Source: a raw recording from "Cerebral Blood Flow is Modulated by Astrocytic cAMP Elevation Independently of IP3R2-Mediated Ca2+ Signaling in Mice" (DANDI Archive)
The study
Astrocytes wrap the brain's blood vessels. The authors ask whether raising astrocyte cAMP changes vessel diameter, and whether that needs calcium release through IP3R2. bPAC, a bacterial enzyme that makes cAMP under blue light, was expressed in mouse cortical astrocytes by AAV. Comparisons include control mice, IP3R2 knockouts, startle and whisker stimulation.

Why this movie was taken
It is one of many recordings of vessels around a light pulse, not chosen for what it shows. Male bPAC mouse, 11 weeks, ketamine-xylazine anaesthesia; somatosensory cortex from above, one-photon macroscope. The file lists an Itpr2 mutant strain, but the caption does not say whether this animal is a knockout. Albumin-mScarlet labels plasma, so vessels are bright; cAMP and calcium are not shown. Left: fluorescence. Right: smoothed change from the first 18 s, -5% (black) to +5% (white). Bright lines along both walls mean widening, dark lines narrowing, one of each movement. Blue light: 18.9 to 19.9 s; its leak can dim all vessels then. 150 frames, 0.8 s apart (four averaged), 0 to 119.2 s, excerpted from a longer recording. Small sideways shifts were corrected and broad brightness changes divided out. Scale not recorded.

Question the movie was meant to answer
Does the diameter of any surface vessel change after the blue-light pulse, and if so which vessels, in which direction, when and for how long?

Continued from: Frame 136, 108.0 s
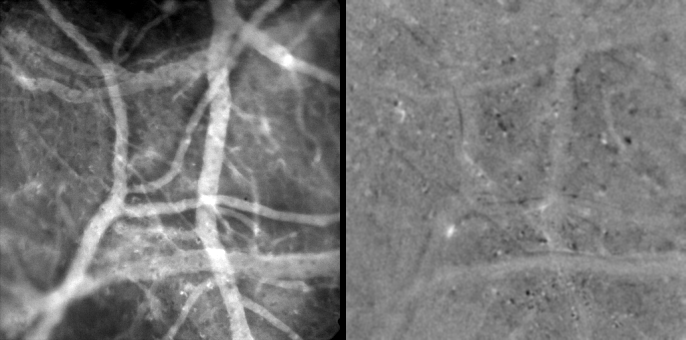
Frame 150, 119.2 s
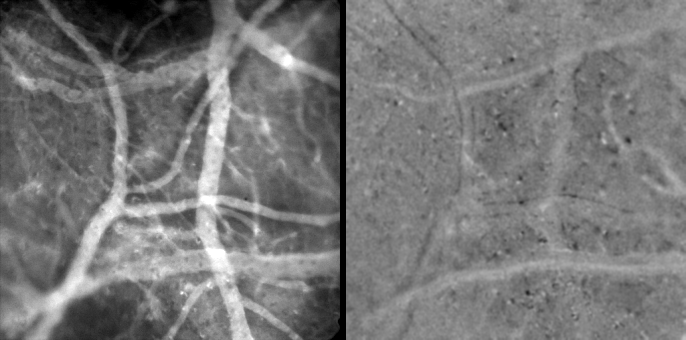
The small arteries stay slightly below their early average diameter, and a shallow narrowing is starting again as the recording ends. The network sits about 0.5 to 0.8% below average from 109 to 115 s and slips to about 1.7% below by 119.2 s, most in the feeder at about 3%, while the curved branch remains near average. The upper left trunk darkens mainly along one wall from 112.0 to 117.6 s, but its diameter also falls, so narrowing contributes. By 119.2 s thin dark lines flank its feeder, and faint ones return along the trunk below the junction and both sides of the inner cross-connecting branch, which fits smooth muscle regaining a little tone. The bright spot below the junction has lost about half its signal by 115.2 s without spreading, so it gives little support to a small branch opening.

The loop fills by 109.6 s, empties by 112.0 s and refills at the end, while the upper broad vessel stays brighter and the lower one keeps shifting lanes, probably exchanging plasma and red cells.

No second dilation of comparable size appeared in almost 100 s after the light, only the brief relaxation near 84 s. The network's widening from about 28 to 53 s remains the only candidate response. Irregular vasomotion, or a direct action of blue light on arterial muscle, could still explain it in this single trial, and neither cAMP nor IP3R2 dependence can be judged.

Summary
Pial arteries supply this cortex, and their smooth muscle sets diameter; veins drain it. Astrocytes, unseen here, could add cAMP-driven signals. The connected small vessels behaved like arteries, changing diameter together in irregular vasomotion, while the thick central trunk stayed within 1%. The arteries narrowed by about 1.4% near 9 s, then widened from 13.6 s to about 1.7% above their early average, before the light. The pulse (18.9 to 19.9 s) dimmed all lumens by leak, without an immediate calibre response. The earlier widening faded by about 25 s. A longer dilation followed from 28 s, peaking at about 2.7% near 37 s (3% or more in the left trunk), and ended abruptly between 53 and 54.4 s. Narrowings followed near 67 s, 73 to 81 s and 87 to about 102 s, the last nearly 3%, interrupted by a brief network-wide relaxation to about 1% above average at 83 to 85 s; another began at the end. Some lines were one-sided, but diameters changed in step, so movement explains little. The broad lower vessel instead reversed its central signal throughout without wall lines; as a probable vein, it was likely exchanging plasma and red cells in flow lanes.

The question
Partly. After the pulse, the left trunk above and below the junction, the curved branch, the cross-connecting branch and the feeder widened by 2 to 4%, starting about 8 s after light-off and lasting about 25 s. Widening at 20.8 s is carried over from before the light. Later narrowing was shallow and intermittent. The probable veins showed no clear calibre change. A light response is plausible but not proven by this trial: its trough-to-peak size, about 2.8%, does not exceed the swing before the light (3.3%) or the one near 84 to 90 s (3.7%), and a later dip lasted about 16 s. Two other recordings of the same animal, with 1 s and 3 s pulses, strengthen the case: their main artery also widened by 3 to 4% within about 10 to 15 s of light onset, and two further bPAC animals also dilated. The available control recording is too blurred to judge, and blue light alone can dilate surface arterioles under ketamine-xylazine [PMC5290324]. The movie cannot test cAMP or IP3R2.

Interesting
1. The broad lower vessel's central band reverses within 0.8 s, from strongly bright at 84.0 s to nearly lost at 84.8 s. Shifting red-cell and plasma streams could cause this, with breathing (2 to 3 Hz under this anaesthesia in another study [PMC5290324]) or heartbeat undersampled by the 0.8 s frames. I am fairly sure it is not calibre, but unsure of the cause. Label red cells and image faster while recording breathing and ECG.

2. All connected arteries relax by 2 to 4% within about 3 s near 83 s and contract again by 89 s, while fine vessels beside the junction fill with signal. A spontaneous, network-wide swing over a minute after the light shows how large the background is. I am confident of the diameter change, less of its link to the filling; average many trials aligned to light and to no-light times.

3. The left trunk below the junction widened by about 3% after the light but narrowed by only about 1% or less at 67 to 90 s, reaching 2% near 100 s. Segments may differ in tone or stiffness. Confidence is moderate; measure calibre by line scans at each segment over many trials.

